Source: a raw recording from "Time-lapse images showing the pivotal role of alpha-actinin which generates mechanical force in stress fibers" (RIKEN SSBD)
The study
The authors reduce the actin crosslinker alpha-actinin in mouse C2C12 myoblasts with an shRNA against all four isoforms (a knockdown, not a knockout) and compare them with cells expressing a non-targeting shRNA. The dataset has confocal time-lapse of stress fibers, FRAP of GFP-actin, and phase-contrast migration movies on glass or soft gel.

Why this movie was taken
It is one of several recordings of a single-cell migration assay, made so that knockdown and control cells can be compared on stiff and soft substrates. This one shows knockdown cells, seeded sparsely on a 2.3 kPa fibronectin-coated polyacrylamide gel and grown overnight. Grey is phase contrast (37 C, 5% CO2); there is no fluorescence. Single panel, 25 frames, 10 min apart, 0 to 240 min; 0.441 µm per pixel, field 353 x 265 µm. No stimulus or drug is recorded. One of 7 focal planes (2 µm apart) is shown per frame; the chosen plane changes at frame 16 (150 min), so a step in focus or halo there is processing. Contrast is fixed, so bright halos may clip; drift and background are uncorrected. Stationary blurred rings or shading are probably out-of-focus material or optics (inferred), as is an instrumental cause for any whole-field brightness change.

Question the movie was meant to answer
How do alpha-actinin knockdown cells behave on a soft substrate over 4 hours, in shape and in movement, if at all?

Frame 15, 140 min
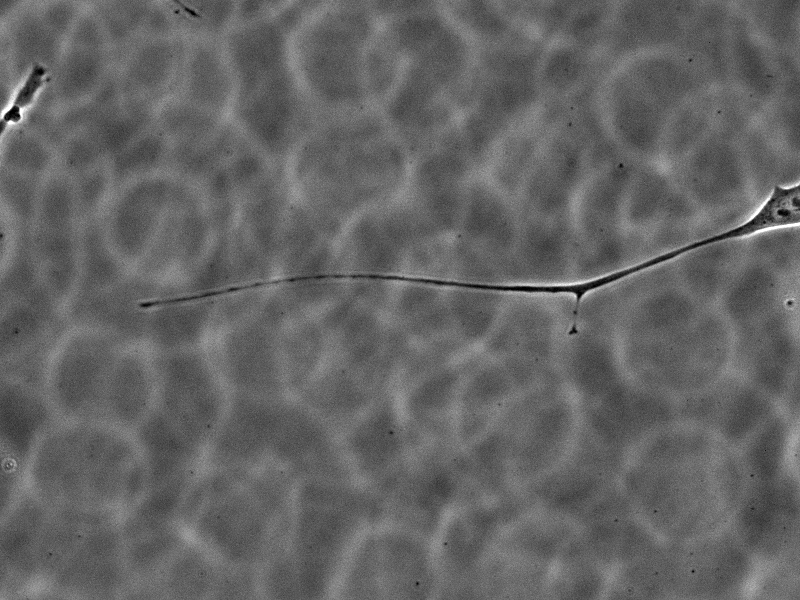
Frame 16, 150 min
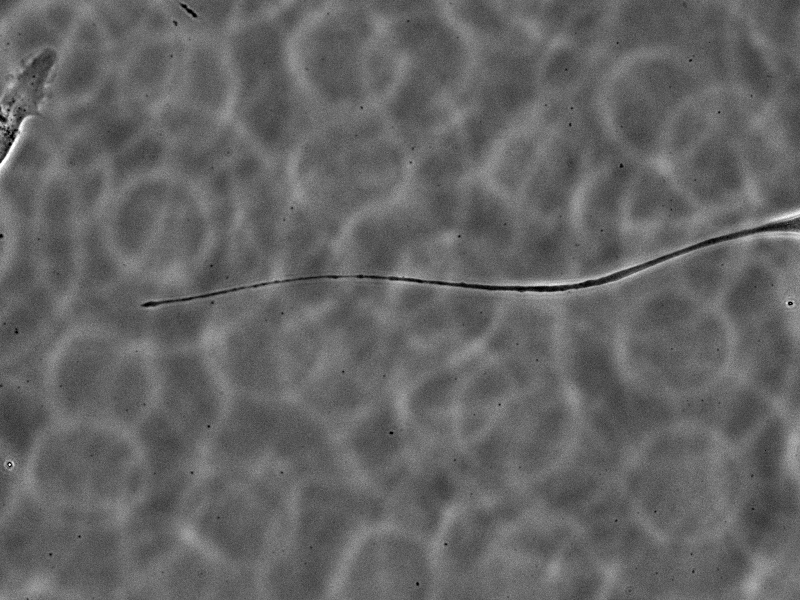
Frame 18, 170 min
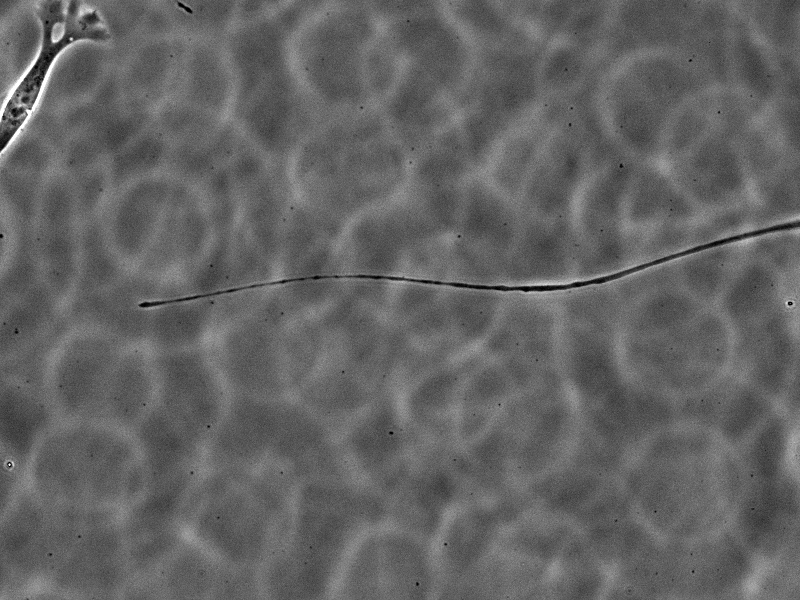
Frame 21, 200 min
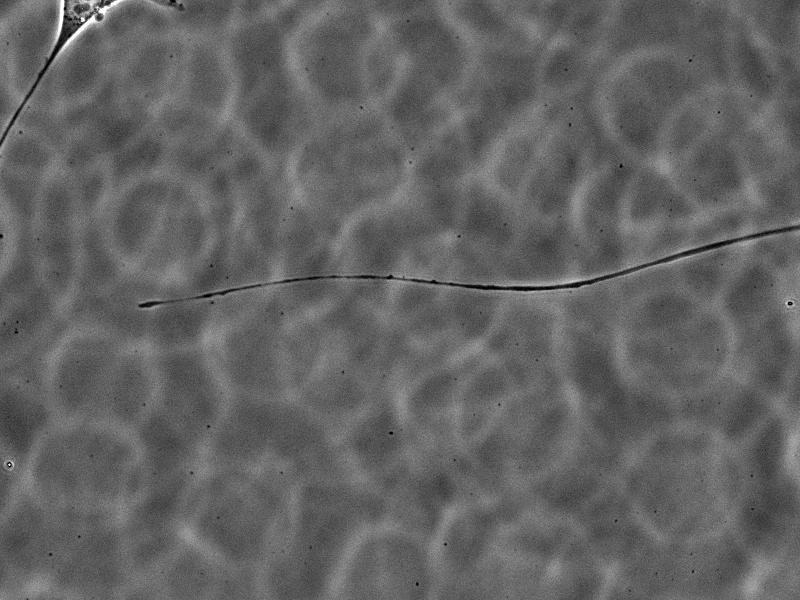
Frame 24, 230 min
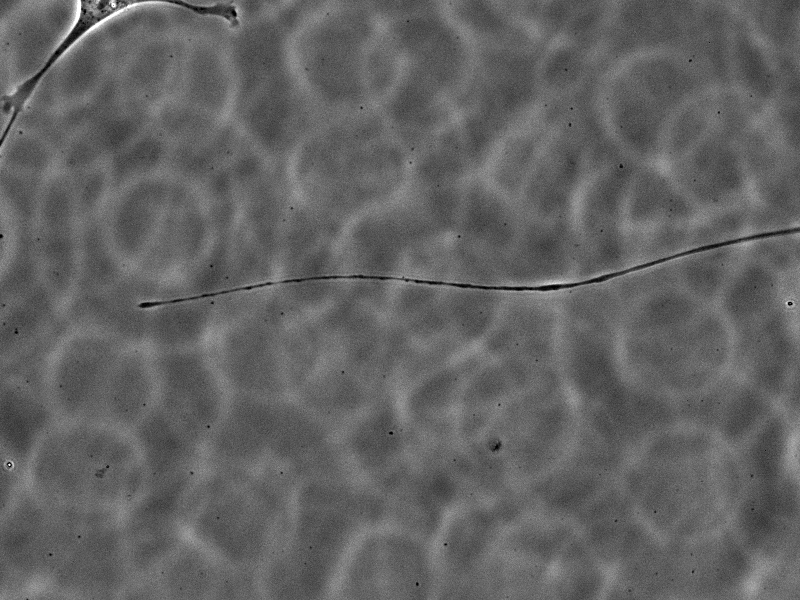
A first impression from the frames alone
The tail keeps its curved path and pinned tip after its side anchor and cell body are gone. Seen: the rear side process is lost between 140 and 150 min. The sharp kink rounds into a smooth curve, but the tail does not straighten. The tip stays within a few µm for the rest of the movie, while about 300 µm of tail remains in view and the nucleus is out of view. Known: a cable under tension and held only at its ends should straighten when a side anchor is lost. Inferred: the tail is gripped at many points along its length, or it carries little tension and lies where it was laid. These readings differ mechanically: the first makes the tail a distributed brake, the second makes it inert. A tail severed beyond the edge of view is a third possibility.

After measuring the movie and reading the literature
A cell's trailing tail stays stuck to gel
When one crawling muscle-precursor cell lost a side branch of its very long tail, only about 15 µm of tail on either side snapped straighter while the older curve barely moved for 90 minutes, which suggests that this tail was stuck to the gel at more points than its tip, though one of four bent tails examined did slide sideways and end up straight.

What was not tested comes first. No adhesion marker, traction map, cut or wider field exists, so the cause is inferred, and the release is one event in one cell.

A C2C12 myoblast depleted of alpha-actinin crawls off on soft gel, paying out a curved tail about 300 µm long. A rear fork holds a kink in the tail until it disappears between 140 and 150 min. If the tail were a taut cable held only at its ends, the whole curve should collapse.

It does not. The kink vertex moved 3.4 µm toward the chord within one interval, but the shift faded to about 0.4 µm some 9 µm away and was nil 25-40 µm toward the cell. The older part, about 174 µm, kept its bow: 9.5 µm before, 9.3 after, 8.9 at the end, with jitter no larger than that of stationary debris. The displayed focal plane switches at the same frame, but a switch cannot shift one spot sideways and leave the rest in place. The 10-min sampling hides how fast the release was.

Two measurements go against a fixed tail. The youngest stretch straightens slowly: the turn falls from 23.7° to 17.1° and the right end creeps about 2 µm. And the then-young tail moved sideways early on.

Other movies are mixed: 3 of 4 bent tails kept their bend. In a second knockdown cell the tail hinged at an interior point while its near end swung, and stayed curved after its tip retracted. In one control a corner lasted 110 min with no visible branch, though fitted cleanly at only three frames. In another control a tail slid about 15 µm sideways while its cell divided, and was later straight. So tails can slide, and no knockdown effect is claimed.

The simplest account for the main tail is attachment at intermediate points, about 80% likely. A free thread with slight tension should straighten within minutes, and a slack one should wander; both are inference. The kink's movement suggests tension nearby. The distal tail could be stuck and nearly slack. Braking, and severing beyond the field, cannot be told.

The likely source paper was not available; the group's review passages do not mention tails. Integrin anchoring of retraction fibers is established, with C2C12 among the cells used, and discrete tethers are described. What is left as new is small: one measured release, confined to about 15 µm per side.

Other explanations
1. Tail held only at tip and cell. Against: local relaxation with still flanks and a persistent distal bow. For: the 0204_4 tail slides sideways, but that is another cell. About 4%.

2. Slack, unattached tail. For: little movement. Against: jitter at the debris noise floor over about 174 µm; vertex moved toward the chord; early flattening. About 8%. A tail that is stuck but nearly slack distally is compatible with the best explanation and is not excluded.

3. A viscous or sticky drag without discrete adhesions, such as surface friction with slow creep. For: creep of the youngest part and the sliding tail in 0204_4. Against: a sharp corner in 0207_14 and the near-still distal part. Counted inside "attachment at intermediate points" only if it holds position; as a separate cause about 8%.

4. Severed beyond the right edge. The join is out of view. No cut end retracts into view. Cannot be settled (about 10%, not exclusive of the best explanation).

5. Focal-plane change at frame 16. The lateral shift is confined to the kink while the older tail shifts 0.02-0.17 µm on average. About 1%. It does alter darkness and beading, which are not used.

6. Knockdown effect. A bend is kept in one control and not in another. Counts (2 of 2 knockdown tails, 1 of 2 control tails) are far too small to decide; no claim is made.

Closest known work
PMC10920918 (opened, passages read), the nearest. Retraction fibers are thin membrane extensions anchored to the substratum via integrins, often broken off as footprints, with αVβ5 integrin prominent in them; C2C12 is a cell line used there. Same: cell line and anchored rear structures. Differs: molecular imaging, no mechanical release. Left as new: one natural release with the extent of relaxation measured.

PMC5674152 (opened, passages read). Integrin-rich migrasomes tether retraction fibers at discrete points, while the fibers often sway. Same: discrete tethers. Differs: NRK/MGC803 cells; this tail does not sway.

PMC7617726 (opened, passages read). Review: retraction fibers are branched tubes anchored to the substrate, about 100 nm wide and tens of µm long. Differs in scale from a tail of about 300 µm.

PMC5478281 (abstract in search only, a check, not opened). Axon shaft zippering under tension: related mechanics, not the same finding.

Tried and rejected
First trace of knockdown 0207_15 gave a bow from below 1 to 8 µm, but it included x=410-450, next to debris that settles on the tail at about frame 17, and a stretch near the cell body. Retraced without these, the bow is 2.1-3.4 µm; the larger figure is withdrawn, and the late distal swing is not used because debris may have moved the tail. Automated corner fit in control 0207_14: large residuals at 12 of 15 frames, mostly because rows left the thin arm. Kymograph of darkness: confounded by the plane change. Frame 14 not used. Traces right of the tail in early frames follow the cell body. In 0204_4, frames 16-18 follow the cell edge and are ignored. The second cell in the main movie trails a nearly straight tail, no test. No knockdown-versus-control statistics.

